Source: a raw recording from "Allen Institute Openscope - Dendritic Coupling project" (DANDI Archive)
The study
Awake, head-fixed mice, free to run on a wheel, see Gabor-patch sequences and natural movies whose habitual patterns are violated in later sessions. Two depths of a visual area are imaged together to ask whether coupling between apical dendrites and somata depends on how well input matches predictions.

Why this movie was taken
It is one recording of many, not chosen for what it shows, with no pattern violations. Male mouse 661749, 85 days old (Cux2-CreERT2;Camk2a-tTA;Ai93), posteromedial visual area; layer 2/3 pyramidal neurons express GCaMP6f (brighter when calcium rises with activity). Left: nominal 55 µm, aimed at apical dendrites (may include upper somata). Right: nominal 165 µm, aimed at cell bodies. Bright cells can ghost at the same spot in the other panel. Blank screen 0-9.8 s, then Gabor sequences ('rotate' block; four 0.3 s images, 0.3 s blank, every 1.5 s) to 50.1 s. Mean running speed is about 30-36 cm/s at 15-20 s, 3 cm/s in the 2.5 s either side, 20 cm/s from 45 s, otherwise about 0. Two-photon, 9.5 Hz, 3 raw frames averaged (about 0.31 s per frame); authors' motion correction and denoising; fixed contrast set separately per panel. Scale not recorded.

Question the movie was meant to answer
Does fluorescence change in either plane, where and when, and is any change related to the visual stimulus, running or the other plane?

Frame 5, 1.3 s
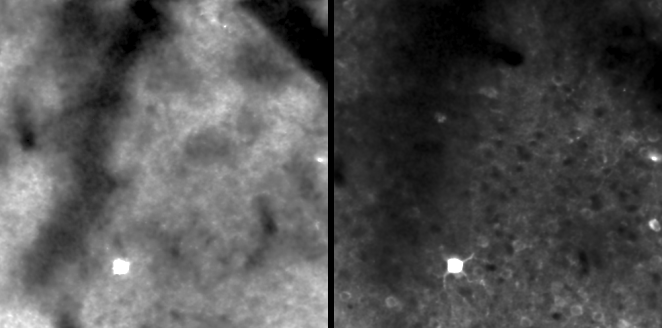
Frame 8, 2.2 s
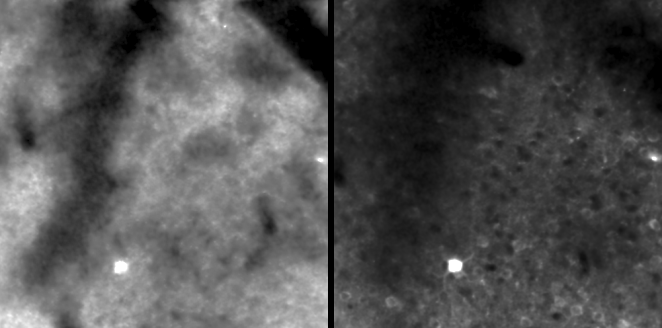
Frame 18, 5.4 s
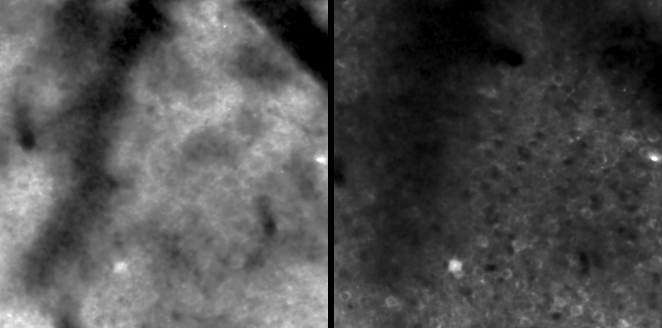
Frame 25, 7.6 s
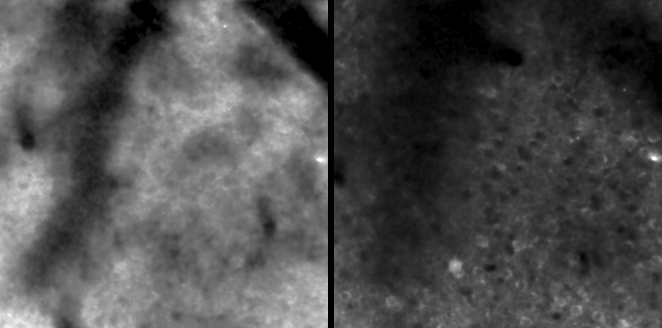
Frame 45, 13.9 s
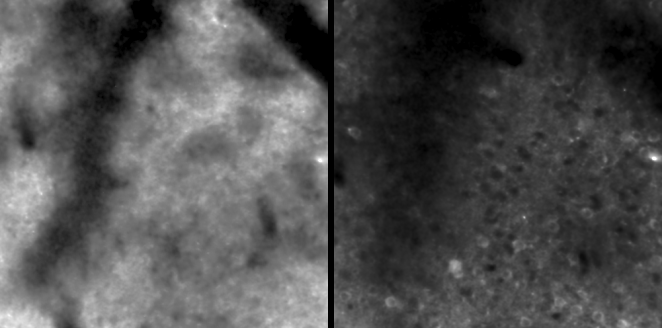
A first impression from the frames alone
Several somata show a second rise about 3 s after a strong event. Seen: the filled neuron bursts at about 0.9 s and rebounds at 3.8 s, then bursts at 38.1-38.5 s and rebounds at 41.3-41.6 s. The edge soma peaks at 38.5 s and rises slightly near 41.3 s. The recurring shaded soma has maxima at 17.0 and 20.2 s. The corner soma saturates from 43.2 to 44.4 s and rebounds at about 46.3 s. Established: the denoising draws on frames up to about 3 s either side, and 3 s is also two stimulus cycles. Inference: the shared interval could be an echo at the edge of the denoising window, a slow population rhythm, or chance. The first pair occurred on a blank screen, so the stimulus cycle alone cannot explain all of it. If it is an echo, some rebounds the notes read as second bursts are not firing. Not every event shows it; the corner soma's first burst has no clear 3 s rebound.

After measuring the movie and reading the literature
Denoising leaves three-second shelves around neural bursts
The denoising applied to this movie smears each strong burst into a faint shelf reaching about 3 seconds before and after it, which can pass for extra activity, but it accounts for only some of the 'second rises' the first reader saw: one of five looks like real activity and two cannot be decided.

The undenoised movie and the denoising network were not available, so the decisive test could not be run. What follows is what the denoised pixels show.

The first reader saw neurons brighten again about 3 s after a burst and suggested an echo from denoising, a slow rhythm or chance. All five named rebounds exist, but they are unlike one another, and at least three comparable events have none.

The footprint of the denoising is clear. In quiet pixels, frame-to-frame noise is negatively correlated 20-21 frames apart in 8 of 8 denoised planes and in 0 of 4 non-denoised planes. It stays at the same frame count at 11.2 and 9.5 Hz, so it belongs to frames, not to brain time, and it follows no video-codec cycle. It fits a filter reaching about 30 raw frames each way. Averaging three frames cannot make it.

Activity carries the same mark in this movie. In 11 of 11 cells the reader did not name, a faint shelf begins about 10 frames before the peak, and in 11 of 11 it ends about 10 frames after. A burst cannot raise calcium 3 s in advance, so the early shelf is made by processing. In two other denoised movies it is only 1-3% of the peak; a fourth has too few cells. Non-denoised movies have no early shelf.

Whether the shelf explains each rebound is inference. The filled neuron's soma is saturated; its dendrites show a brief peak, a plateau, a bump of 6-14%, then a fall 10-11 frames after the first peak in both bouts. I read that plateau as denoising, and its bump probably so (about 70%). But only 3 of 9 unnamed events checked show a bump at +9 to +10, the simulated filter shoulders without clearly rising, and I could not recover the real filter.

The shaded soma goes against the echo: its second peak is larger than the first and overlaps running. The edge soma's plateau outlasts the window. The corner soma's rise comes 10 frames after onset, but 7 of 23 cells peak within one frame of it, more than the 1.8 expected, so it leans towards real activity. One of five rebounds is therefore probably real, two are undecided and two are probably denoising.

A shared rhythm is unlikely: none of five other movies has an excess of second peaks near this lag.

The record does not describe the denoiser. The nearest paper I opened (PMC10555843) already says such methods bias fast signals. What is added is one measured instance: in this movie, faint plateaus within about 3 s of a strong burst, before or after, should not be counted as firing without the undenoised data.

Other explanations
1. Real second bursts. Shaded soma: about 90%. Second peak larger than first, plateau 0.83 of first peak while its other event shelves are 0.07-0.16, overlapping the 15-20 s run. Corner soma: about 65%. 7 of 23 cells peak within one frame of f148 (null mean 1.8, p=0.002, frame chosen afterwards) while the mouse runs; against, f148 is exactly 10 frames after a saturated onset. Edge soma: about 60%; plateau outlasts the window. Filled neuron: about 30%.
2. Slow population rhythm near 3 s: about 5%. Against: no excess at this lag in 5 other movies; at the filled/edge rebound only 1 of 23 cells peaks within a frame of f132 or f133 by automatic detection, below the 1.8 expected.
3. Stimulus cycle, 2 x 1.5 s: about 3%. The first pair is on a blank screen; not tested further.
4. Saturation and focal movement. Saturation distorts filled and corner somata, not dendrites. Focal shift with running at f148 is not excluded.
5. Averaging or video coding. Averaging 3 frames cannot link frames 20 apart; codec phase test negative.
6. Chance grouping of unlike events: about 40% as part of the story; 3 comparable events lack the rebound.

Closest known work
Nearest opened: PMC10555843 (SUPPORT; passages). Same: methods such as DeepInterpolation predict a frame from past and future frames, giving 'high bias in the denoising outcome' when signals are fast for the frame rate. Different: no shelf or step at the window edge in the passages read. Left over: only a measured instance of that bias, before and after bursts, in this dataset.
- PMC10766531 (SRDTrans; passages): distorted fluorescence kinetics at low imaging speed; no edge shelf in passages read.
- PMC12552699 (FAST; passages): over-smoothing of fast signals; no edge shelf.
- PMC9931589 (DeepCAD-RT; passages): marginal artefacts between batches, a different artefact.
- PMC8833814 (DeepInterpolation): not in the open collection; its 30-frame window is from memory.
- PMC10192216, PMC10860604: opened by keyword; no denoising text.

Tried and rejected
- Excess of second peaks at +8 to +10 frames: main only, window chosen afterwards; pre-set p=0.07.
- Free 30-weight kernel recovery: non-unique. Parametric kernels with and without an edge term: poor fits, no useful difference.
- Left ghost as an unsaturated copy of the filled neuron: saturates too.
- Non-denoised event steps: no step in 3 of 4 sides; other4 after the peak had median 0.038 (random-time p=0.0005, sign p=0.19), consistent with ordinary calcium decay, so the after side alone is not diagnostic; the before side is.
- Scripts that failed: checks.

